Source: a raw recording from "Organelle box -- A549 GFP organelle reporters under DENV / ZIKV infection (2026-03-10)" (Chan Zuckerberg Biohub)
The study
Live A549 human lung adenocarcinoma cells, each well carrying one GFP-tagged organelle marker, were imaged in 3D every 6 h on a spinning-disk confocal in two uninfected wells, a Dengue-virus well and a Zika-virus well. The collection allows organelle markers and label-free cell appearance to be compared across these conditions.

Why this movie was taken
It is one of 16 fields from Dengue well C5 with this marker, and was not chosen for what it shows. Left: GFP-tagged G3BP1, a marker for stress granules, as a maximum projection that may not span the whole cell depth (gamma 0.7, fixed contrast; the brightest parts can saturate). Right: label-free phase of the same field, one plane. There are only 4 frames, at 0, 6, 12 and 18 h after the first frame; filming began a few hours after virus was added, exact delay and dose not given. Scale 0.353 µm per pixel. No channel reports which cells are infected. Cells can move, divide or detach unseen between frames, and bleaching, drift and focus were not corrected. Fields of one well may overlap and are not independent replicates.

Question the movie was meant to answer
Do the distribution and brightness of GFP-G3BP1, and the shape and number of the cells, change over 18 h in a Dengue-infected well, and if so, how, when and in which cells?

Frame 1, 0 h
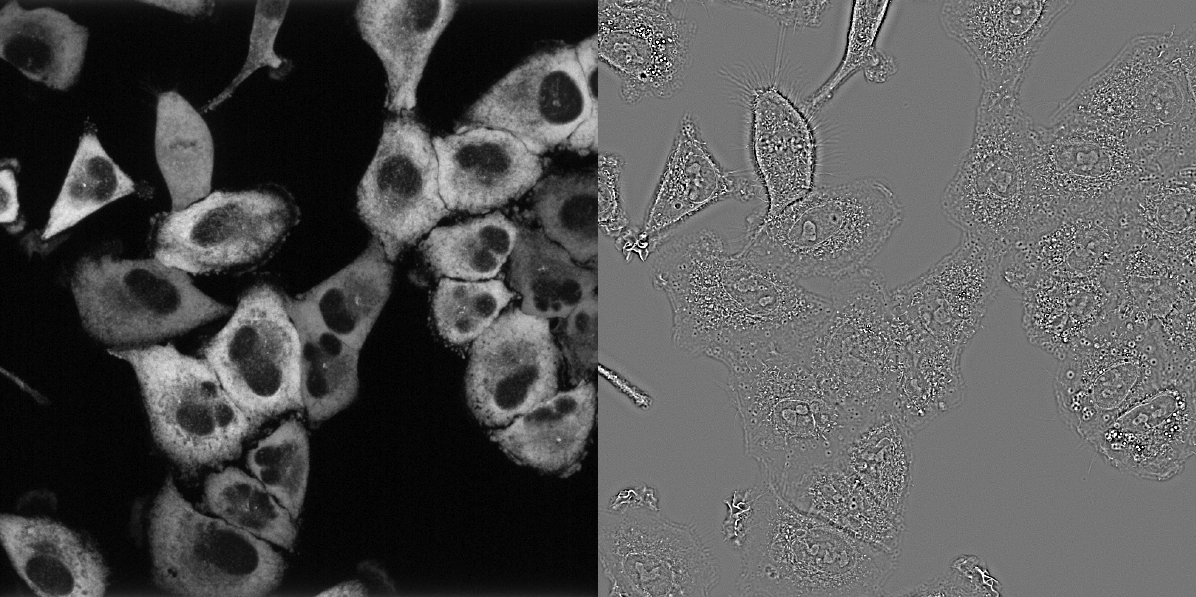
These A549 lung epithelial cells carry GFP-tagged G3BP1, an RNA-binding protein normally dispersed in the cytoplasm. When stress stalls translation, for instance after PKR senses double-stranded RNA, untranslated mRNAs accumulate and G3BP1 condenses with them into stress granules. Dengue replicates its RNA on ER membranes, which can shield it from sensors. In other work its subgenomic RNA binds G3BP1 [PMC4081823] and infection often blunts granule assembly [PMC5225315], so an absence of granules would not mean an absence of virus. The movie asks whether G3BP1 redistributes, and whether cells change shape or are lost.

At this first time point, G3BP1 is overwhelmingly in its dispersed, unstressed form: it fills the cytoplasm and is largely excluded from interphase nuclei. Many cells show one or a few tiny puncta, such as the one over the nucleus of the triangular cell. Uninfected cells of the same experiment carry similar puncta, so these are a baseline feature rather than a sign of stress. No cell shows a field of large granules. Cells differ severalfold in brightness, probably through unequal expression of the tagged protein. One spindle-shaped cell is in mitosis, probably metaphase: G3BP1 pervades it except for a dark central bar, presumably the chromosome plate, and phase shows retraction fibres holding it down. Most neighbours are spread and attached, although a few at the edge of the right-hand cluster contain conspicuous vesicles or droplets. Nothing yet distinguishes infected cells.

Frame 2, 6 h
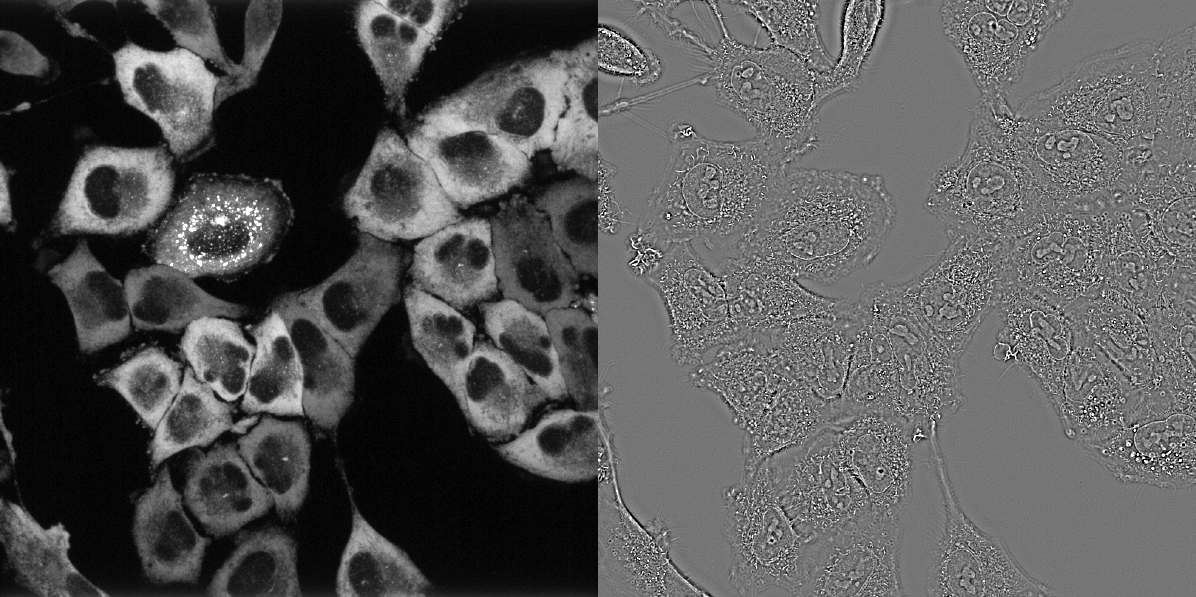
One cell has condensed its G3BP1 into bright granules, probably stress granules. The oval cell that sat below the mitotic cell was evenly filled at 0 h; it now holds about a hundred granules, densest around the nucleus, while its diffuse cytoplasmic signal has dropped by roughly a quarter, as expected if existing protein was recruited rather than newly made. Puncta over the nucleus probably lie above or below it in the projection. The cell stays spread and attached in phase, so this looks like a stress response, not death.

Its neighbours keep G3BP1 dispersed, which argues against a field-wide stress such as heat or medium change and for a trigger inside this cell. Isolated granule-bearing cells also appear by now in two other fields of this dengue well but in none of three uninfected fields, so a viral trigger is plausible, though infection of this cell is not shown. Viral RNA activating PKR is one guess. Another is RNase L, which in A549 cells given double-stranded RNA gathers G3BP1 into smaller, rounder bodies without needing PKR [PMC7008361]; G3BP1 alone cannot tell the two apart.

Meanwhile the population has grown: the large dim cell below is apparently replaced by two similarly dim cells, and the cluster beneath has more, smaller cells, suggesting unseen divisions. The mitotic cell has left that state, though its daughters cannot be traced with certainty.

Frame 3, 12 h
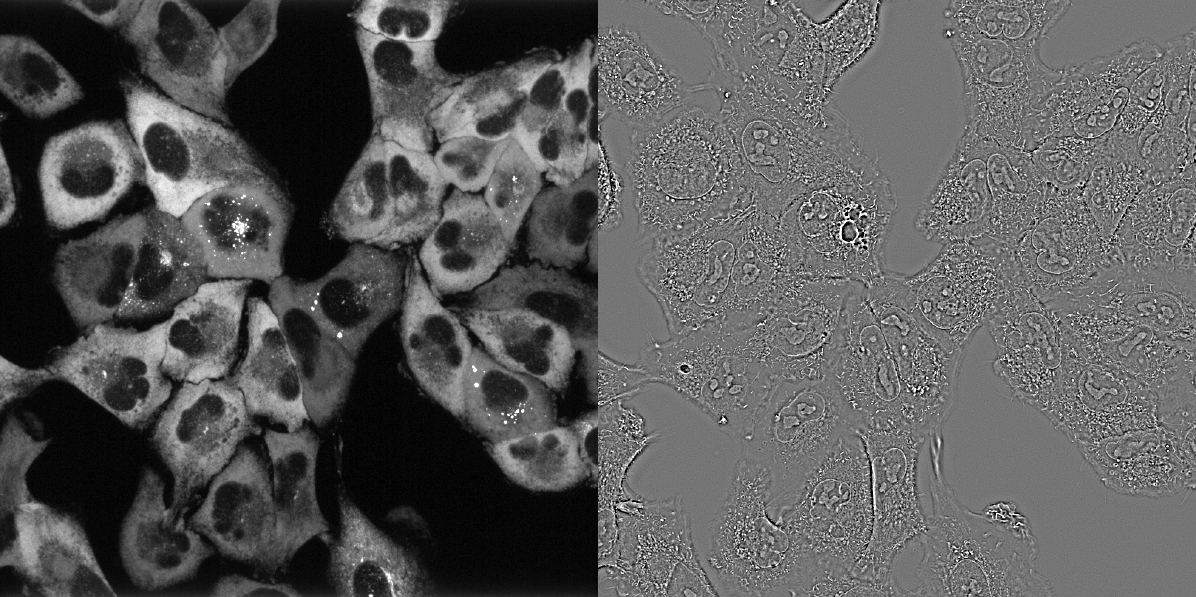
Granule assembly is now occurring in several scattered cells, out of step with one another. The right-hand member of the dim pair, evenly filled at 6 h, has condensed G3BP1 into a juxtanuclear clump and many small granules; its likely sister has not. The diffuse signal has slipped in both sisters, so the fall cannot be put down to recruitment alone. Larger granules appear in a cell bridging the two clusters and in one low in the right-hand cluster, and smaller ones in a cell higher in that cluster and in one at the lower edge. G3BP1 also begins to gather in a second way: two adjoining cells at the left edge of the right-hand cluster, and another above them, show faint, smooth enrichments beside the nucleus without granules.

The earlier granule-filled cell, if the cell now in its place is the same one, has fewer than half its former granules and a more even cytoplasm, suggesting partial disassembly, although its total signal is lower too. Its remaining granules crowd between the nucleus and large new vacuoles seen in phase, perhaps swollen endolysosomes or ER.

The brightest cells mostly stay dispersed, as equally bright cells do in uninfected wells, arguing against G3BP1 overexpression as the trigger. Asynchronous viral RNA sensing would fit, but infection remains unmarked. Granule-bearing cells remain attached, so this is not yet overt death, and the population has grown further.

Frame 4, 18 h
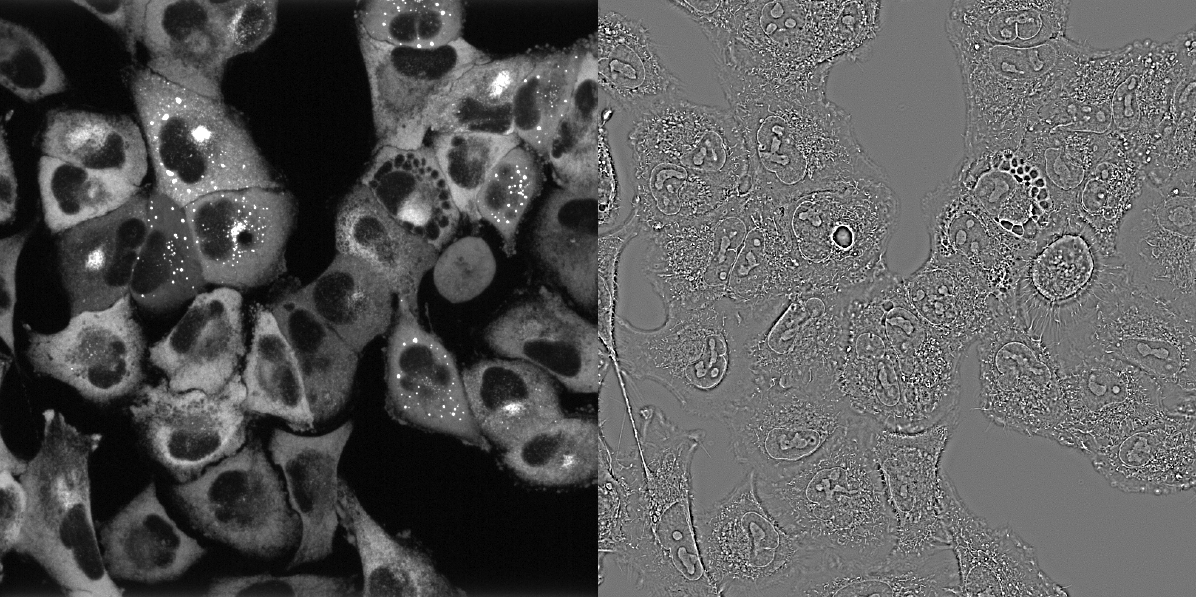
Granule assembly has spread further, and G3BP1 now takes two clear forms. Discrete round granules fill the bright upper cell that was evenly filled at 12 h, the binucleate cell at the top edge, whose diffuse signal has fallen, and cells in the right-hand cluster. In about ten cells G3BP1 also gathers in a compact juxtanuclear patch. The left dim cell has gained such a patch, while its neighbour now shows scattered round granules instead of its earlier clump. The granular cell low in the right-hand cluster has apparently done the reverse, now holding a patch and smaller granules. Such exchanges suggest that some patches are clustered granules; smoother ones could, speculatively, be protein drawn to viral RNA at perinuclear ER, but dengue RNA is unmarked.

Assembly remains reversible: the bridging cell has lost its large granules, keeping only a faint juxtanuclear cluster. The first responder holds about as many granules as at 12 h, now around one large vacuole that may have formed by fusion; it has neither recovered fully nor returned to its 6 h state. Expression level is a poor explanation, since both bright and dim cells respond here and equally bright uninfected cells do not.

Another cell is newly packed with vacuoles around its nucleus, beside an enlarged G3BP1 patch, yet remains attached. A rounded, evenly filled cell with retraction fibres is probably mitotic, and a bright cell at the left is apparently replaced by two. The field shows asynchronous stress without widespread cell loss.

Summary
G3BP1 normally disperses through the cytoplasm. When translation stalls, it condenses with untranslated mRNAs into stress granules, and it can disperse again on recovery. At 0 h nearly every cell was in the dispersed state, with only the tiny puncta that uninfected cells also carry. By 6 h one spread cell had moved much of its G3BP1 into about a hundred granules, and its diffuse signal fell. By 12 h several scattered cells had granules, out of step with one another, a few had faint juxtanuclear enrichments, and the cell occupying the first responder's place had fewer granules and new vacuoles. By 18 h granules had appeared in more cells, including bright ones, and about ten cells held juxtanuclear G3BP1 patches. A cell bridging the clusters lost its large granules between 12 and 18 h, so assembly is reversible. Meanwhile the population grew denser, with probable mitoses at 0 and 18 h. Cells sensing viral RNA at different times would produce this asynchrony, through PKR, whose target eIF2α is phosphorylated after 12 h in dengue-infected A549 cells [PMC10653888], or through RNase L, which forms its own G3BP1 bodies in A549 cells [PMC7008361]. The movie shows neither virus nor sensor.

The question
The movie answers partly. G3BP1 distribution clearly changes: one cell by 6 h, several by 12 h, and by 18 h roughly seven or eight of about 40 cells with conspicuous discrete granules, plus others with patches only. Bright G3BP1 spots rise about sixfold here over 18 h, and five- to sixfold in two other fields of this well, but do not rise consistently in three uninfected fields, where no cell forms a granule field or a large patch. This ties the change to the dengue well, although one well cannot exclude a well effect and no label shows which cells are infected. Diffuse signal falls in some granule-forming cells, most clearly the first responder at 6 h and a bright binucleate cell at 18 h. Mean cell brightness falls about 13%, close to the 7–11% in uninfected fields, and bleaching and focus are uncorrected, so no population-wide change can be claimed. Cell number rises from roughly 28 to 45 by 12 h and then levels off near 40 (hand counts, edge cells uncertain), probably through division, although migration may contribute. Most cells stay spread; two develop large vacuoles, at 12 and 18 h, and one rounds at 18 h, probably for mitosis.

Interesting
1. Juxtanuclear patches, common at 18 h and faintly begun at 12 h, often occur without discrete granules and were not seen in uninfected fields. One cell went from clump to scattered granules and another apparently the reverse, so some patches are probably clustered granules; smoother ones may be G3BP1 gathered at viral replication membranes or in a crowded perinuclear region. Staining for dsRNA, NS3 and TIA1 or eIF3, plus cycloheximide to dissolve true stress granules, in cells with and without RNase L, would separate these from one another and from RNase L bodies.

2. Both strongly vacuolated cells have condensed G3BP1, and in both the gathering apparently preceded visible vacuoles: granules in the first responder, a faint patch in the second. Stress could drive ER or endolysosomal swelling; elsewhere G3BP1 condensates also plug damaged endolysosomes [PMC10686833]. The association rests on two cells, so confidence is low. LAMP1, ER and galectin-3 markers with faster imaging would test it.

3. Probable sisters, the dim pair, responded differently: one condensed G3BP1 by 12 h, the other formed a patch by 18 h. With granule loss elsewhere, this suggests cell-specific timing and perhaps cycling: sporadically oscillating granules were reported in dengue-infected Huh7 cells, though a later study of the same line found none [PMC5225315]. No cell here was seen to lose and then rebuild its granules. Confidence is moderate for asynchrony, low for cycling. Imaging every few minutes with an infection reporter, with and without PKR, would test this.

